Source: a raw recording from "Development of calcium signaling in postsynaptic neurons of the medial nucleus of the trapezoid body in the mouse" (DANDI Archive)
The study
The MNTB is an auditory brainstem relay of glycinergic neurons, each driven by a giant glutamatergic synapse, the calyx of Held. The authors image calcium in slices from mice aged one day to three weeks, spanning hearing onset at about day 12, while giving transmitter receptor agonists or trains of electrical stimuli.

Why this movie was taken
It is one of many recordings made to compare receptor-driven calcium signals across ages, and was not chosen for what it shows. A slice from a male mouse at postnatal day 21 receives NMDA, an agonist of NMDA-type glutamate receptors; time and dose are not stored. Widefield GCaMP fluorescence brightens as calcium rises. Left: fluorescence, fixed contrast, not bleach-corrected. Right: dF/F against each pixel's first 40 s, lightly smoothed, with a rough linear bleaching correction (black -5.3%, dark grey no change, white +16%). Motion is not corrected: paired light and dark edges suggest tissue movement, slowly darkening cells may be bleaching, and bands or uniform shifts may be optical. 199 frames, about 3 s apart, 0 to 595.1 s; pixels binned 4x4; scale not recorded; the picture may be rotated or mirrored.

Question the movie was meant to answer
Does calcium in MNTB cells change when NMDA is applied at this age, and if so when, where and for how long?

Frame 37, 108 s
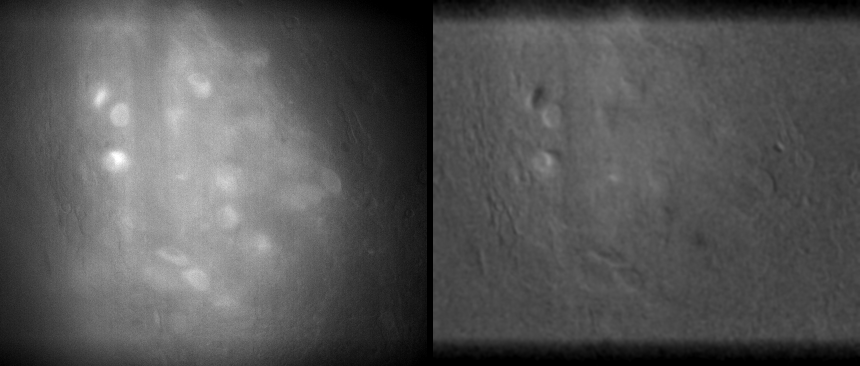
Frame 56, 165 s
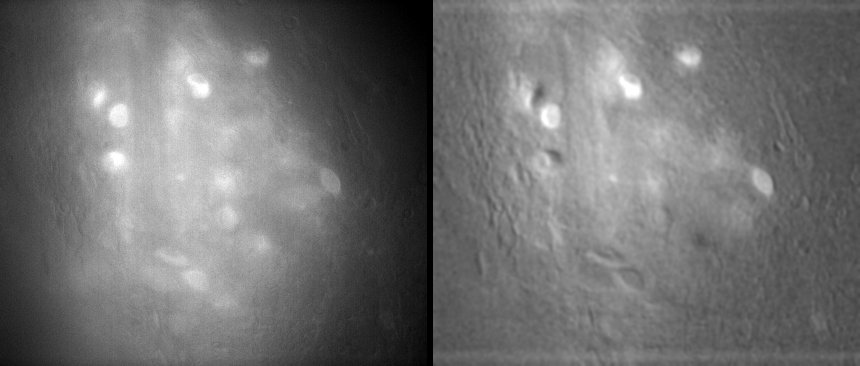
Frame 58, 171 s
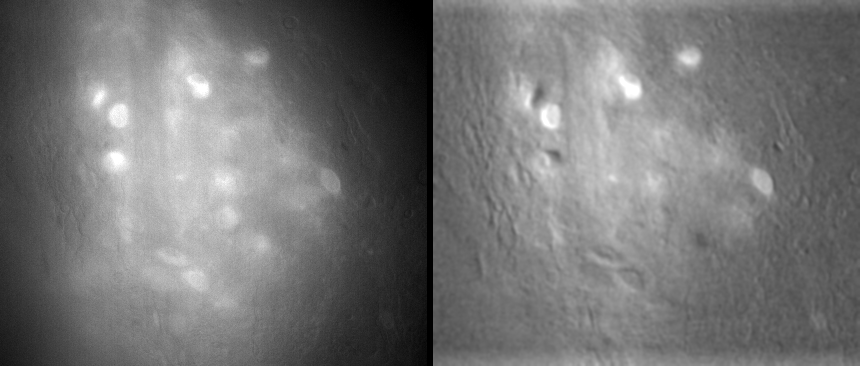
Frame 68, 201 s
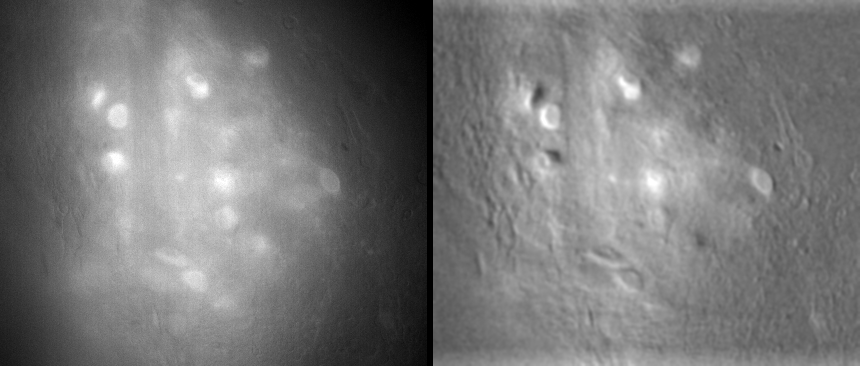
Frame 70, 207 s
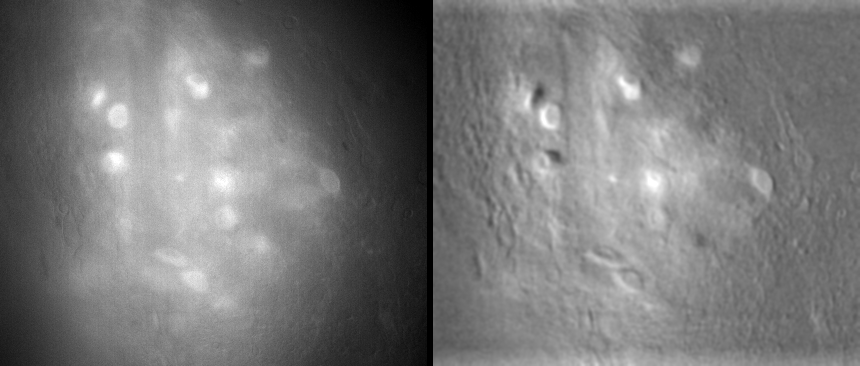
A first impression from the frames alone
Each soma's calcium episode ends on its own clock instead of with a shared washout. Seen: the upper-border, far-edge and upper central somata fade from about 180 s while the mid-nucleus soma is still rising. That soma fades as the one below it rises, and the last responder peaks near 330 s and is half down only by about 427 s. The notes put time above half-height at roughly 75-170 s, and apart from the upper-border soma no cell shows a clear second episode. Inference: termination tied to each cell's own onset fits cell-intrinsic shut-off, such as calcium-dependent NMDA receptor inactivation, depolarisation block, or recruited extrusion and mitochondrial uptake, better than falling agonist everywhere.

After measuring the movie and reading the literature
Staggered fading cells: cause cannot be told
In one brain slice from a three-week-old mouse given NMDA, 13 of 17 measured nerve cells lit up one after another and 6 of the 13 had half faded before the last one lit, but the five earliest cells began to fade almost together, so the movie does not show that each cell switches itself off.

The reader's claim needs two things: that cells stop at different times, and that each stop is tied to that cell's own start. The first is seen. The second fails in 5 of 13 cells and is not decided in the other 8.

The source paper finds P21 MNTB neurons nearly silent to NMDA (mean 2.7%), and the two other P21 slices opened were almost silent. In this slice, after drift correction, tracking and background subtraction, 13 of 17 chosen somata show an episode, starting from 114 to 307 s. Six of the 13 are half faded before the last begins; an automatic cell set gives 8 of 16.

I then simulated the competing cases. If every cell ran its own clock, 80%-decay time should follow onset in the early five with slope 0.98; the real slope is 0.08. They start over 39 s but cross 80% decay within 183-201 s, just after the upper glow peaks at 174-177 s. Five cells are few, but private clocks predict otherwise. The later eight follow onset (80% slope 0.96), though their half-decay times do so less firmly (0.93 +- 0.41). A shared waning from 180 s gives late and early slopes of about 1.0 and 0.15, matching both groups. Timing therefore cannot separate it from self-termination. Amplitude argues against simple waning, since the last cell reaches 0.94 of the early mean where 0.09-0.22 is predicted, but only if responses scale with agonist. All-or-none late responses would escape that test.

Space complicates the picture. Onset runs top to bottom (rho 0.81) and the diffuse glow rises and falls in the same order, close to one of the reader's own refuting conditions. Yet near neighbours can differ by about 100 s, and a simulated sweep fits badly. Four cells also step up together at about 132 s. Without background subtraction, most of the stagger disappears, although the late steps of J and L remain visible.

The pattern repeats in 0 of 5 other movies; the three younger slices respond nearly in unison.

Cause is untested. Drug times are not stored, and there is no second pulse, voltage or blocker. Non-simultaneous starts are known in hippocampus (PMC12839610) and minute-long recovery in spinal slices (PMC3490774). What remains new is one P21 MNTB slice in which weak NMDA responses are recruited over about three minutes. Interest is low.

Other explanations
1. Shared waning of agonist from about 180 s, with late cells firing all-or-none or near-saturated responses, about 22%. For: reproduces both groups' slopes and the count of early fades; the upper glow peaks at 174-177 s. Against: needs full-size onsets at 225-307 s in falling agonist; a proportional response predicts 0.09-0.22 of early amplitude, seen 0.94.

2. Cell-intrinsic shut-off with agonist still present (the reader's), about 13%. For: late eight 80% slope 0.96; new full-size onsets while 6 of 13 have half faded. Against: early five slope 0.08 where 0.98 is predicted. Required tests (known drug timing, longer NMDA, second pulse, voltage, blockers) cannot be run on this movie.

3. Local agonist arrival and departure, about 15%. For: cells and glow share the order. Against: close neighbours differ by about 100 s; sweep simulation fits badly; depth proxies show no relation to onset (rho 0.24 and -0.14, both n.s.).

4. Artefact of drift, focus, bleaching or subtraction producing the pattern, about 5%. For: stagger is mostly hidden without background subtraction, where half-on range is 117-192 s and 0 cells are half-off before the last onset. Against: late steps in J and L are visible unsubtracted; 80% timing survives four backgrounds.

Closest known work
Nearest: PMC12839610 (opened, passages). Hippocampal cultures and slices respond non-simultaneously to glutamate, domoate and KCl, with a delay of about 80 s for domoate in slices, attributed to early GABA release. Same: cells under one bath stimulus start at different times. Left as new: the same kind of stagger in P21 MNTB under NMDA, over about 190 s, with early cells half faded before the last starts; one slice only, mechanism unknown.

PMC13679670 (opened in part; source): same preparation; population averages, no per-cell onset or decay analysis at P21 in the parts read.

PMC3490774 (opened, passages): a 10 s glutamate pulse in adult dorsal horn gives transients of about 139 s, repeatable without desensitisation. Same: one-to-two-minute calcium can be ordinary. Differs: AMPA-receptor driven, other region.

PMC4731592 (opened, passages): calcium-induced NMDA receptor inactivation in CA1; the proposed mechanism, but for synaptic currents.

PMC10408042 and PMC12867824 (spreading depolarisation): seen in search only, not opened.

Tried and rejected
Off-versus-on slope as proof of private clocks: rejected, because shared waning from 180 s gives the same late slope and 0.83 pooled half-off (tau 60 s). Shared washout at 240 s (late slope 0.72-0.74) or 330 s (0.04-0.06), and a 0.6 s/px sweep (0.65-0.67), fit worse. Position alone: 61% of onset variance. Depth proxies: no correlation. A tracking script failed and was rerun.

Could processing have produced it? The right panel is uncorrected for motion, so I used the left panel, which is 8-bit, 4x4 binned and contrast-clipped. At most 0.1% of pixels saturate. The display gamma was inferred from agreement between panels (slope 0.96 versus 0.68). Widefield light from other depths is the main hazard. The movie keeps raw frames 2-200, so excerpting did not create it, but it may end before cell O recovered. Cell M has a late step near 540 s, so its tail is doubtful: half-off 379 or 460 s depending on detrending.

Automatic responder counts in other movies are approximate, and those movies were shown at half the frame rate. Searches found no matching report.

